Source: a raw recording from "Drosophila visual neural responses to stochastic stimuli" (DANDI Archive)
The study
The authors image neurons of the motion-detection circuit in the optic lobe of living fruit flies by two-photon microscopy during visual stimulation. They alter ion channel expression in single cell types to ask whether and how the timing of inputs to the direction-selective T4 and T5 cells affects speed tuning.

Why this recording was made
It is one of many, here from a female control fly with no manipulation listed; others in the set carry RNAi against a calcium or potassium channel in Tm3. Axons of Tm3 neurons, excitatory medulla inputs to T4 (light edges), express GCaMP6f, which brightens as calcium rises. One grey fluorescence panel; 195 frames, each the average of 4 raw frames, about 0.31 s apart, 0 to 59.69 s, excerpted from a longer session. Times assume 13 Hz (the series header says 3 Hz, taken to be an error). Averaging hides faster changes. Contrast is fixed; bleaching is uncorrected. Frames appear already motion-corrected, so black margins and jumps may occur. Scale, orientation and the stimulus during this clip are not recorded; horizontal stripes or uniform flicker are probably stray stimulus light. The clip was not chosen for its content and may be uneventful.

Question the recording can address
Does fluorescence in the Tm3 axons change during the clip, and if so where, when and how uniformly?

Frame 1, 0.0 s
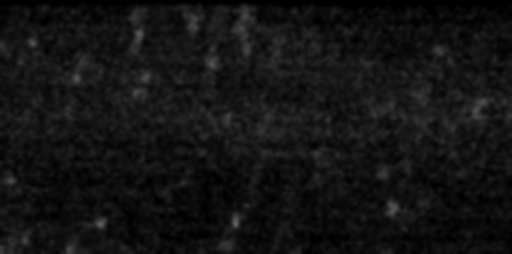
Tm3 neurons carry news of brightening from the outer medulla to T4, the first direction-selective cells of the fly's light-edge pathway. From other work, photoreceptors drive the lamina cell L1, which releases less glutamate when light increases. This relieves inhibition on Tm3, which depolarizes, opens voltage-gated calcium channels and releases acetylcholine onto T4 dendrites in medulla layer 10. T4 compares this input with signals from neighbouring points in visual space that arrive with different timing, so how fast Tm3 rises and decays should influence which speeds T4 prefers. GCaMP6f reports the calcium step in the axons, a proxy for voltage and release. This control fly shows how Tm3 axons behave with their channels unmanipulated.

At the start, most of the axonal tissue gives weak signal, consistent with calcium near rest, though a single frame provides no baseline. Only a few compact spots and short, elongated segments stand out, clustered along two opposite borders of the imaged strip with dim, diffuse neuropil between them. They are probably axon shafts or swellings crossing the focal plane. Their extra brightness could mean higher calcium, but also more indicator or better focus; only changes over time can separate these.

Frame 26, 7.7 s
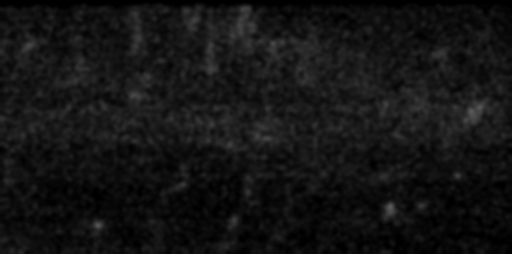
Tm3 axons show no clear, sustained calcium rise over these eight seconds, although the visual stimulus probably changes partway through. Fine, regular stripes cross the field until about 5 s, then give way to broad bands that shift position between frames. If both are stray stimulus light, the stripe spacing corresponds to roughly 180 Hz at the stated imaging rate, as a projector refreshing a steady image would give, whereas broad bands imply brightness changing more slowly. The axons do not visibly react to the switch. In other work, Tm3 calcium rises when light increases [PMC6845231], so these axons may view a weakly stimulated part of visual space, or respond too little or too briefly to survive averaging and noise.

The compact spots and short segments along both borders mostly stay in place, which fits fixed axon shafts or swellings with indicator-rich or well-focused membrane. By the end, several spots near one border are weaker while a thin oblique process nearby is easier to see; such opposite changes in neighbours probably reflect slight tissue movement through the focal plane. The central neuropil looks brighter at 7.7 s, but the bands cross it, so this is not good evidence of Tm3 activation.

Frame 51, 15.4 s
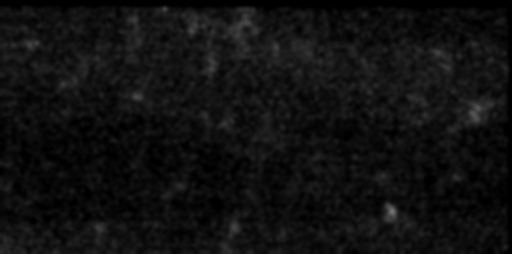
Tm3 axons again show no sustained or coordinated calcium change, even though the stray light changes twice. The broad bands last until about 10 s, fine stripes run from 10.2 to 15.1 s, and bands are back at 15.4 s, so the two patterns alternate about every 5 s, as stimulus periods separated by steady light would. The fine stripes, near 180 Hz, are probably projector refresh too fast for Tm3 to follow, so quiet axons then are unsurprising. Quiet during the bands says more: these axons may view a part of visual space that was weakly stimulated, or respond with changes lost in averaging.

The central neuropil is dimmer at 15.4 s than at 7.7 s, but the bands crossing it have moved too, so this is not evidence that calcium fell. One compact border swelling becomes about a fifth brighter than in the first seconds while a segment and a spot along the same border dim by about a fifth, and the large swelling at one end of the strip gains a thin tail at 12.9 s. These opposite, uncoordinated changes fit slow focus shifts better than a shared response, though brief local calcium changes remain possible.

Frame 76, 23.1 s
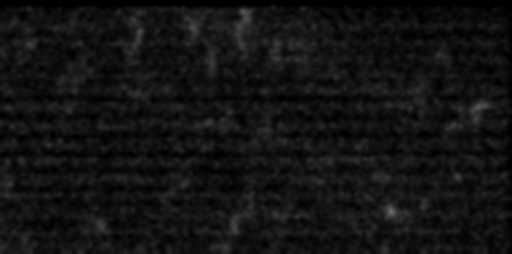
Tm3 axons still show no shared, lasting calcium rise through a full banded period, 15.4 to about 20 s, and into another run of fine stripes from 20.3 s. If this is stray stimulus light, the bands are the part likely to carry brightness changes the fly can see, so their failure to raise mean axonal calcium is the more informative. Small or fast responses could still be lost in averaging and noise.

The clearest change is in shape. The patch at one end of the strip, earlier called a swelling, stretches into an oblique process by 19.1 s and looks thin and bent by 23.1 s, so it is probably a bent or branched axon segment cut at varying depths. Axons do not remodel this way in seconds, so tissue movement is likelier. The shifting black margin also indicates movement.

A spot near the opposite border peaks at 16.6 s, alongside a briefly visible neighbour, then fades. A local calcium transient is possible, but the margin also jumps then and the other spots along that border dim together around 16 s, favouring refocusing. The roughly parallel shafts along the other border look sharper by 23.1 s, consistent with Tm3's columnar layout.

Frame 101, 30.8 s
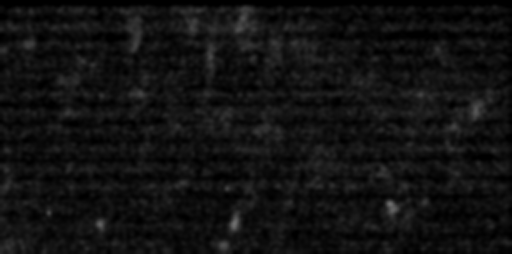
Tm3 axons still show no shared calcium rise, but one segment brightens unsteadily. Near the border opposite the parallel shafts, a thin, bent segment at 23.1 s becomes a more compact, brighter swelling by 28.3 s, and is bright again at 30.8 s after a dip at 30.2 s. A smaller spot along that border nearly vanishes at 25.5 s, then returns, while a third changes little and the opposite shafts do not brighten. Slow calcium accumulation in one axon is possible, but the accompanying change in shape makes a focus shift likelier.

At 29.5 s a faint process runs from near the shafts across the neuropil toward the brightening swelling. If continuous, it suggests that structures at the two borders can belong to the same axon, as expected for Tm3 axons crossing medulla layers.

The fine stripes last until about 25 s, broad bands run from about 25.5 to 29.8 s, and the stripes are back at 30.2 s. The segment is bright in both the bands and the later stripes, so neither pattern of stray light explains it.

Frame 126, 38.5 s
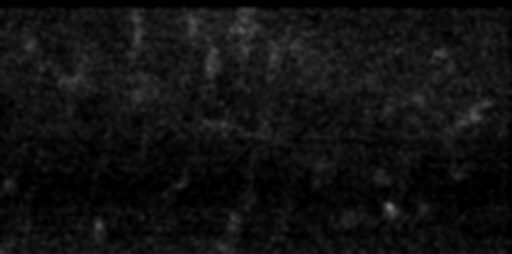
Tm3 axons still show no shared, lasting calcium rise, and neighbouring segments again change independently. Along the border opposite the parallel shafts, an elongated segment that was bright at 30.8 s dims by 33.2 s, partly recovers at 34.5 s, then stays mostly faint and diffuse, while a compact swelling further along remains bright throughout. A local calcium fall in one axon is possible. However, the compact patch at the end of the strip looks forked at 32.0 s and becomes a thin oblique process from 34.5 s, supporting the earlier reading of a bent or branched segment cut at varying depths. The parallel shafts persist, one looking thicker at 38.5 s.

The fine stripes run on to about 35.1 s and broad bands follow from 35.4 s, a fourth switch of this kind without a matching axonal response. At 38.5 s a broad dark band, probably a lapse in stray stimulus light, lowers the background around the compact swelling but leaves it bright. Its signal is therefore likely real indicator fluorescence, though whether it reflects raised calcium or abundant GCaMP6f remains unresolved.

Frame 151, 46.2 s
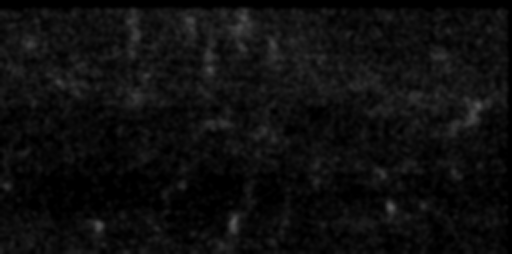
Tm3 axons still show no shared calcium rise, but the elongated segment that faded after 33 s recovers. It brightens by 39.7 s, dips at 42.5 s, and is again clear from 43.7 s through 46.2 s. Recovery argues against bleaching as the cause of its earlier loss. The compact swelling further along the same border changes the other way, ending smaller and dimmer than at 38.5 s, and a third spot there weakens around 40.3 and 43.7 s, then returns. The background is similarly dark around these structures at both ends of the interval, so stray light cannot easily explain the contrast.

Independent calcium changes in separate axons are possible. However, the patch at the end of the strip again alternates between compact and oblique, so focus shifts probably contribute.

Fine stripes run from 40.3 to 45.2 s, when broad bands return. The segment brightens before the stripes appear and stays bright after they go, so they are unlikely to drive it. The parallel shafts persist with only small fluctuations.

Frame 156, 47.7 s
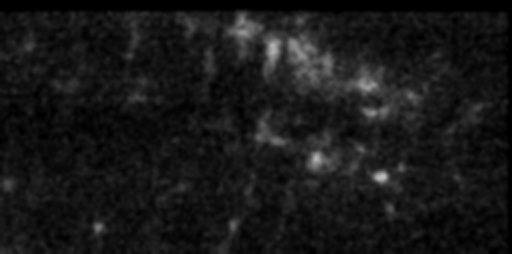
A group of neighbouring Tm3 axons now shows the first clear, shared calcium rise of the clip. Activity is absent or marginal through 47.1 s. At 47.4 s it is faint and confined to the deep swellings and the end of the shaft-side band farthest from the shafts; by 47.7 s it is strong. It then fills two roughly parallel bands: one runs obliquely from the border with the shafts, the other is a deeper row of swellings. Two shafts at the edge of the active group brighten, while those farther along barely change. Focus shift or stray light fits poorly, because quiet structures keep their places and the increase follows axonal shapes.

The bands probably represent arbors of adjacent columns in two medulla layers, since Tm3 is known to branch in several. Brightening over one patch of visual space would depolarize these columns together and open their calcium channels. The rise comes about 2 s into a period of banded stray light, but four earlier such periods brought none, so what the fly saw remains unknown.

Much of the neuropil that looked diffuse evidently held indicator-filled axons at low calcium. The persistently bright border spots do not join in, supporting focus or indicator abundance over activity there.

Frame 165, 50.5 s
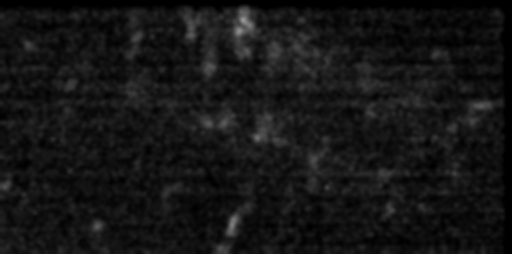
The active group of Tm3 axons holds raised calcium for just over two seconds, then most of it falls sharply between 49.8 and 50.5 s. The population also shifts: by 48.6 s the far end of both bands is fading, and although it partly rebounds at 49.2 s, by 49.8 s the strongest signal lies toward the opposite flank, where shafts and deep swellings that were quiet or faint at 47.7 s have brightened. Neighbouring columns view neighbouring points in space, so a brightening that moved or changed position could recruit them in sequence. All dim at 49.5 s and rebound at 49.8 s; a second response or brief defocus could explain this.

From 48.6 to 49.2 s a thin process emerges below the deep row, reaching to the far border, probably an axon leaving the medulla for the lobula, where Tm3 also terminates. Its lower segment outlasts the bands, so this border segment may join in, but it had already been brightening slowly for seconds, which makes the link uncertain.

The fall, fast enough for calcium clearance with GCaMP6f, begins in the same frame as the fine stripes return, suggesting that a stimulus change ended the drive; a small margin shift means focus loss could contribute.

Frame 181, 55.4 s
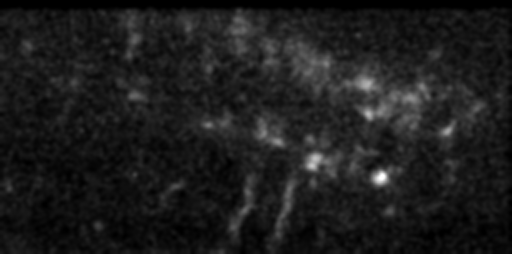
The Tm3 axons return to rest, then an overlapping set of columns shows a second shared calcium response. Most of the raised signal is gone by 50.8 s and the last, in a shaft at the edge of the late-active flank, fades by about 51.4 s, while the persistent border spots stay visible, so calcium clearance explains the end of the first response better than focus loss.

The axons stay quiet through 55.1 s, then both bands brighten strongly by 55.4 s, far beyond frame-to-frame scatter. The same two-layer pattern after about 8 s suggests a repeated visual drive to these columns, though the stimulus is unrecorded. The response is again uneven: it is strongest away from the late-active flank, whose shafts change little, it extends further toward the opposite end than the first did, and one deep swelling dominates.

Two thin processes now reach from the deep row to the far border, probably axons heading for the lobula. One includes the persistent border segment, which is no brighter than at 50.5 s. The fine stripes give way to broad bands in the same frame as this rise, so a stimulus change may have triggered it. Earlier switches brought no such prompt rise, so the switch alone is not sufficient.

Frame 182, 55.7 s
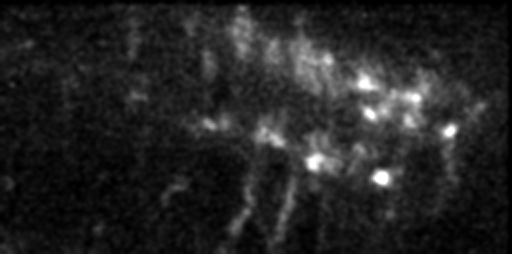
The second Tm3 response is still building: within about 0.3 s, calcium climbs further in both bands, so influx still outpaces clearance. The largest gains are in compact swellings of the shaft-side band toward its far end, which roughly double and now stand out from diffuse neighbouring signal. Shafts in the middle of that band and several deep swellings also brighten. The dominant deep swelling grows too and reaches the display limit, which hides its full rise.

The late-active flank begins to join: its innermost shaft and the nearby deep swellings roughly double, while the shafts farther out change little. The rise is therefore graded across the column array rather than sharply bounded, as drive reaching some columns later or more weakly would produce. The margin moves, and better focus may add to the sharpening, but it would not readily explain gains across both bands.

The two processes probably bound for the lobula change far less than the swellings. Calcium entry may be concentrated at swellings, probably release sites, rather than along connecting axon. A swelling at the band's end also brightens, with a faint process trailing from it.

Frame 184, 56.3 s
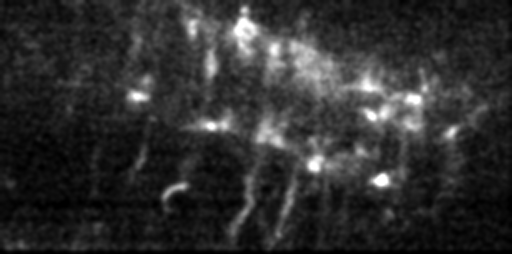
Tm3 calcium now rises in the late-active flank while the group that led this response stops gaining. Between 55.7 and 56.3 s, several shafts on that flank brighten and the deep swellings opposite them strengthen, including an outlying one that goes from barely visible to bright. The swelling at the far end of the shaft-side band dims, while most others there hold or weaken slightly. The first response also reached this flank late, so the repeated order favours a stimulus that moves or steps across visual space, successively relieving inhibition on neighbouring columns, though the delay may differ.

Focus contributes: the margin jumps, and the curved border segment sharpens and brightens along with a thin process below the outlying swelling, probably another lobula-bound axon. Refocusing could exaggerate the flank's gain. However, the brightening builds over two successive frames in both layers, and the two established connecting axons change little, so real calcium entry probably accounts for much of it.

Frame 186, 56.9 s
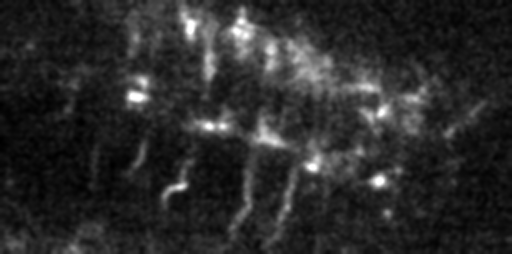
Calcium is now clearing from the Tm3 axons at the end of the array that led this response, while the late-active flank stays raised. Swellings at the far end of the shaft-side band weaken over two successive frames, and one of the brightest falls close to its surroundings. Over the same 0.6 s, the flank's shafts hold or brighten, and a second lobe strengthens beside the outlying deep swelling. This extends the sequence seen in the first response, as expected if visual drive passes from one set of columns to the next, though the stimulus is unknown.

Focus shift accounts for part of the fading: the margin moves, the swelling at the band's end becomes a thin oblique process, and one of two adjacent swellings dims while the other stays bright.

The curved border segment now continues upward as a faint process toward the deep row, so it is probably another lobula-bound axon cut at varying depths. The two established connecting axons stay visible with little change.

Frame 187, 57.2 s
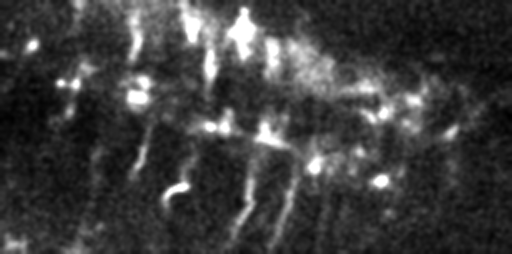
Calcium jumps across nearly the whole array within 0.3 s, and the response now reaches Tm3 axons beyond the late-active flank. The flank's outer shaft nearly triples and lengthens, both lobes of the outlying deep swelling intensify, and deep swellings and a separate spot farther out go from faint or undetectable to bright in the same frame. Shafts and deep swellings in the middle of the array also gain, and compact far-end swellings that had been fading regain much of their loss; only the diffuse part of the shaft-side band changes much less. Earlier recruitment ran stepwise from the far end to the flank, but this simultaneous rise looks more like renewed brightening seen by many columns than a passing wave.

Better focus probably adds to it: shafts sharpen, and the patch at the band's end turns compact again. The background lifts slightly, but too little to explain these local gains.

The thin connecting processes brighten too. The curved border segment and one of the two established axons gain more than half, and the process below the outlying swelling about doubles. Calcium is therefore probably rising in lobula-bound axons along with their columns, although refocusing could do the same.

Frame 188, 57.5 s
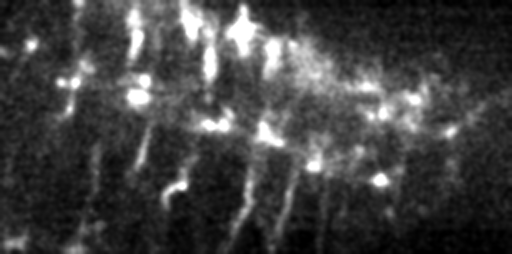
Tm3 calcium stays high across both bands, with little net change after the jump at 57.2 s, so influx now roughly balances clearance on this timescale. The flank's shafts and outlying deep swellings, including the cluster farthest out, keep their brightness for a second frame. This supports a real, sustained calcium rise there rather than a one-frame focus artefact, although the brightest swellings are too close to the display limit to show small further gains.

The remaining differences are mostly in outline. In the deep row, two neighbouring swellings partly merge, while the large swelling beside them loses its diffuse upper part and narrows, as slight tissue movement would produce.

The curved border segment thins and dims a little, and the two established connecting axons also weaken slightly, while a faint process below the outermost cluster is easier to follow. These small mixed changes fit refocusing. But the process below the outlying swelling holds its gain, and the curved segment and one established axon stay well above their level before the jump, so calcium rising in some lobula-bound axons remains likely.

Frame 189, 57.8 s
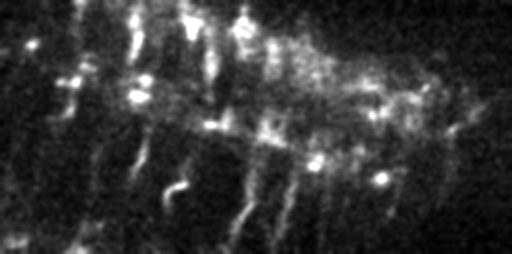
Calcium is now clearing from Tm3 axons in the middle of the array, so the balance at 57.5 s was brief. Within 0.3 s, three neighbouring shafts there dim clearly, as do the deep swellings below them. One swelling that was near the display limit now shows a darker centre between its branches. The late-active flank loses much less: its outer shaft stays bright and its paired deep swellings shrink only slightly. The two layers falling together in the same columns suggests that drive to those columns has weakened, letting pumps and exchangers outpace influx, as GCaMP6f is fast enough to show.

Focus contributes, since thin processes appear at the far end while one beyond the flank fades. However, the connecting axon below a middle column dims by about a sixth while the one below the flank's paired swellings holds, each matching its own column, so defocus alone fits poorly. The curved border segment loses only a little. This match suggests that calcium in the lobula-bound axons follows their columns rather than staying constant while the swellings change.

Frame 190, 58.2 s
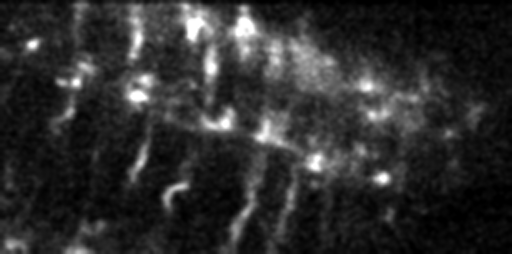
Calcium clearance now spreads from the middle of the array to both ends. On the late-active flank, which barely fell at 57.8 s, the outer shaft dims and narrows, the upper of its paired deep swellings weakens, and the outermost cluster fades. At the far end, several shaft-side swellings drop towards the diffuse background. Drive to these columns has probably weakened, letting calcium removal outpace entry. Most of the middle columns stop falling: two of their shafts hold while the next toward the far end loses another fifth, and one lobe of a deep swelling brightens as it becomes cup-shaped.

Focus contributes, because a thin process now links the middle deep swellings along their layer and the margin shifts. Such a lateral link may be a Tm3 branch spreading between columns, though overlapping axons could look the same. The established lobula-bound axons and the compact spot at the far border persist, so general defocus cannot readily explain the losses. With one frame, a lasting decline is not yet certain.

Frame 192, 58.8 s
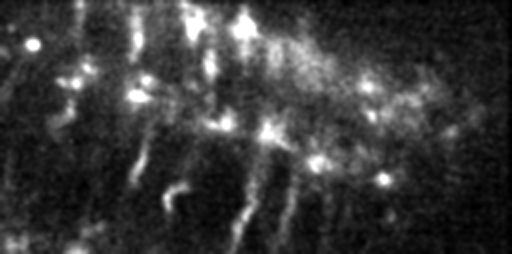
Calcium in the Tm3 axons does not keep falling, so the spread of clearance to both ends at 58.2 s was not the start of a lasting return to rest. The outermost deep cluster weakens further for one frame, and the flank's shaft dims with it, but both recover by 58.8 s. The cluster's three swellings and the separate compact spot farther out end brighter than at 58.2 s, while the flank's paired deep swellings stay bright throughout. Renewed calcium entry after a brief lapse in drive could produce this.

Movement probably explains much of the rebound, because the margin shifts as the spot turns rounder and far-end swellings blur and sharpen again. The background also lifts slightly, but it is already raised while the cluster is dimmest.

The lateral link along the deep row fades as focus changes, leaving its identity unresolved. The established lobula-bound axons remain steady, consistent with the response being strongest in the two layers of swellings and shafts.

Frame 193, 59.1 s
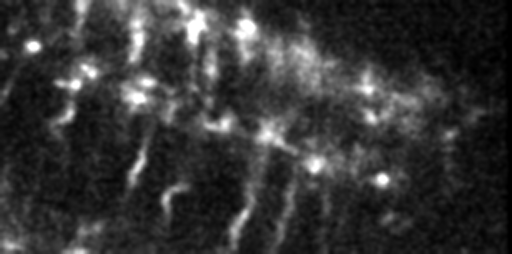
Calcium falls again in the Tm3 axons of the middle columns, so the recovery at 58.8 s did not restore a steady high level there. Within 0.3 s, a middle shaft loses about a third of its signal and the two deep swellings nearest it dim clearly, while the brightest shaft-side swellings nearby stay high. On the late-active flank, the inner shaft holds, and the paired deep swellings and outermost cluster change little. This uneven loss, again in both layers, suggests that drive to some columns is weakening and calcium removal is outpacing entry there, though one frame cannot establish a trend.

Focus contributes: swellings look more diffuse while thin processes below the deep row and beyond the flank become easier to trace. Overall dimming is unlikely, because the axon below the flank's paired swellings keeps its signal. The curved border segment and the upper part of one established axon, which lie below the middle columns, lose about a fifth, so calcium may be falling along these axons as well as in the swellings.

A short part of the lateral link still runs from one deep swelling toward its neighbour, so a branch remains plausible.

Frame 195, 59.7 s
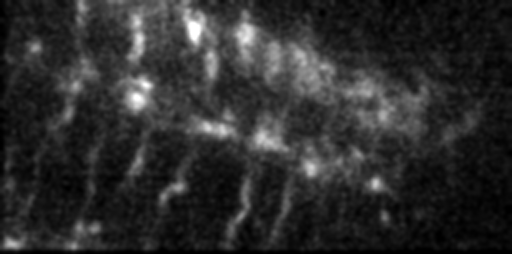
Tm3 axons lose signal at both ends of the array over 0.6 s, but this last fall is only weak evidence of calcium clearance. The outermost deep cluster and the compact spot beyond it fade over two successive frames, while compact far-end swellings dissolve into diffuse signal. Middle columns and the flank's paired deep swellings hold better. Weaker drive at the edges is possible, but the lobula-bound axon below the flank's paired swellings, steady through earlier falls, now loses about half its signal although those swellings lose far less, and the margin shifts, so focus change probably accounts for much of it.

The new plane clarifies the anatomy. The curved border segment continues as a faint process to the deep row, and two more thin processes appear toward the late-active flank, roughly parallel to the others. This supports one axon per column heading for the lobula.

The clip ends with both bands still raised, about 4.3 s after this response became clear, so it outlasts the first, roughly 3 s, and its full decay goes unseen. The broad bands of stray light are still present; the first response fell when fine stripes replaced them, so a continuing stimulus may explain the longer rise.

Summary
Tm3 neurons carry brightening signals to T4. From other work, light relieves L1's inhibition of Tm3, calcium enters its terminals and acetylcholine is released onto T4 dendrites. From 0 to about 47 s, Tm3 axons stayed near rest: isolated spots and shafts fluctuated independently, largely through focus shifts. Stray light meanwhile alternated about every 5 s between fine stripes, probably projector refresh near 180 Hz, and broad bands.

At 47.4 to 47.7 s, neighbouring axons brightened together in two bands, probably arbors in two medulla layers, the deeper perhaps where T4 receives input. Activity shifted toward one flank by 49.8 s, then cleared by about 51 s. A second response appeared between 55.1 and 55.4 s. It was strongest toward the opposite end at 55.7 s, recruited the flank between 55.7 and 56.3 s, and jumped across nearly the whole array and beyond the flank at 57.2 s. Calcium then fluctuated unevenly and remained raised at 59.7 s. Successive activation of columns viewing neighbouring points in space fits the early order, but the stimulus is unknown. Thin processes below the deep row are probably lobula-bound axons.

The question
Yes, fluorescence changes, but the movie answers only partly. It shows clearly that two shared rises occur, from about 47.4 to 51 s and from about 55.4 s to the end. Both involve the two bands and follow axonal shapes. Comparing 0.0 and 38.5 s with 55.7 and 57.5 s shows the contrast. The rises are not uniform: at 55.7 s most of the flank is weak while the other end is bright, whereas at 57.5 s the flank is among the brightest regions. Focus shifts blur the size and timing of local changes, especially at 59.7 s, and the brightest swellings reach the display limit. The cause, true kinetics and effect of ion channel manipulation cannot be judged from this control clip.

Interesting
1. Both responses reached the same flank late, by about 2 s in the first and 1 s in the second. This could mean visual drive crossing successive columns, or columns differing in delay. The order is fairly certain, the cause is not. Reversing the direction of a moving edge should reverse the order if drive sets it; a full-field flash would test for differing delays.

2. The connecting axons, barely visible at rest, brighten several-fold in the second response, and in the same order as their columns: two at 55.4 s, the curved one by 56.3 s, one below the flank mainly by 57.2 s. This weakens the idea that calcium entry is confined to swellings and supports one lobula-bound axon per column. Confidence is moderate, as focus and saturation interfere. Faster volumetric imaging with a calcium-insensitive red marker, plus localisation of calcium channels, would test this.

3. Two strong responses follow about 47 quiet seconds. Both lie within periods of broad bands: the first began about 2 s into one and fell as fine stripes returned, the second began at a switch. Yet four earlier banded periods brought no shared rise, and another control fly with the same alternation began a similar response during fine stripes. The link may therefore be chance; Tm3 may be selective for certain stimuli or places, or its gain may change with behavioural state. Confidence is low. Aligning stimulus logs and recording walking would separate these.

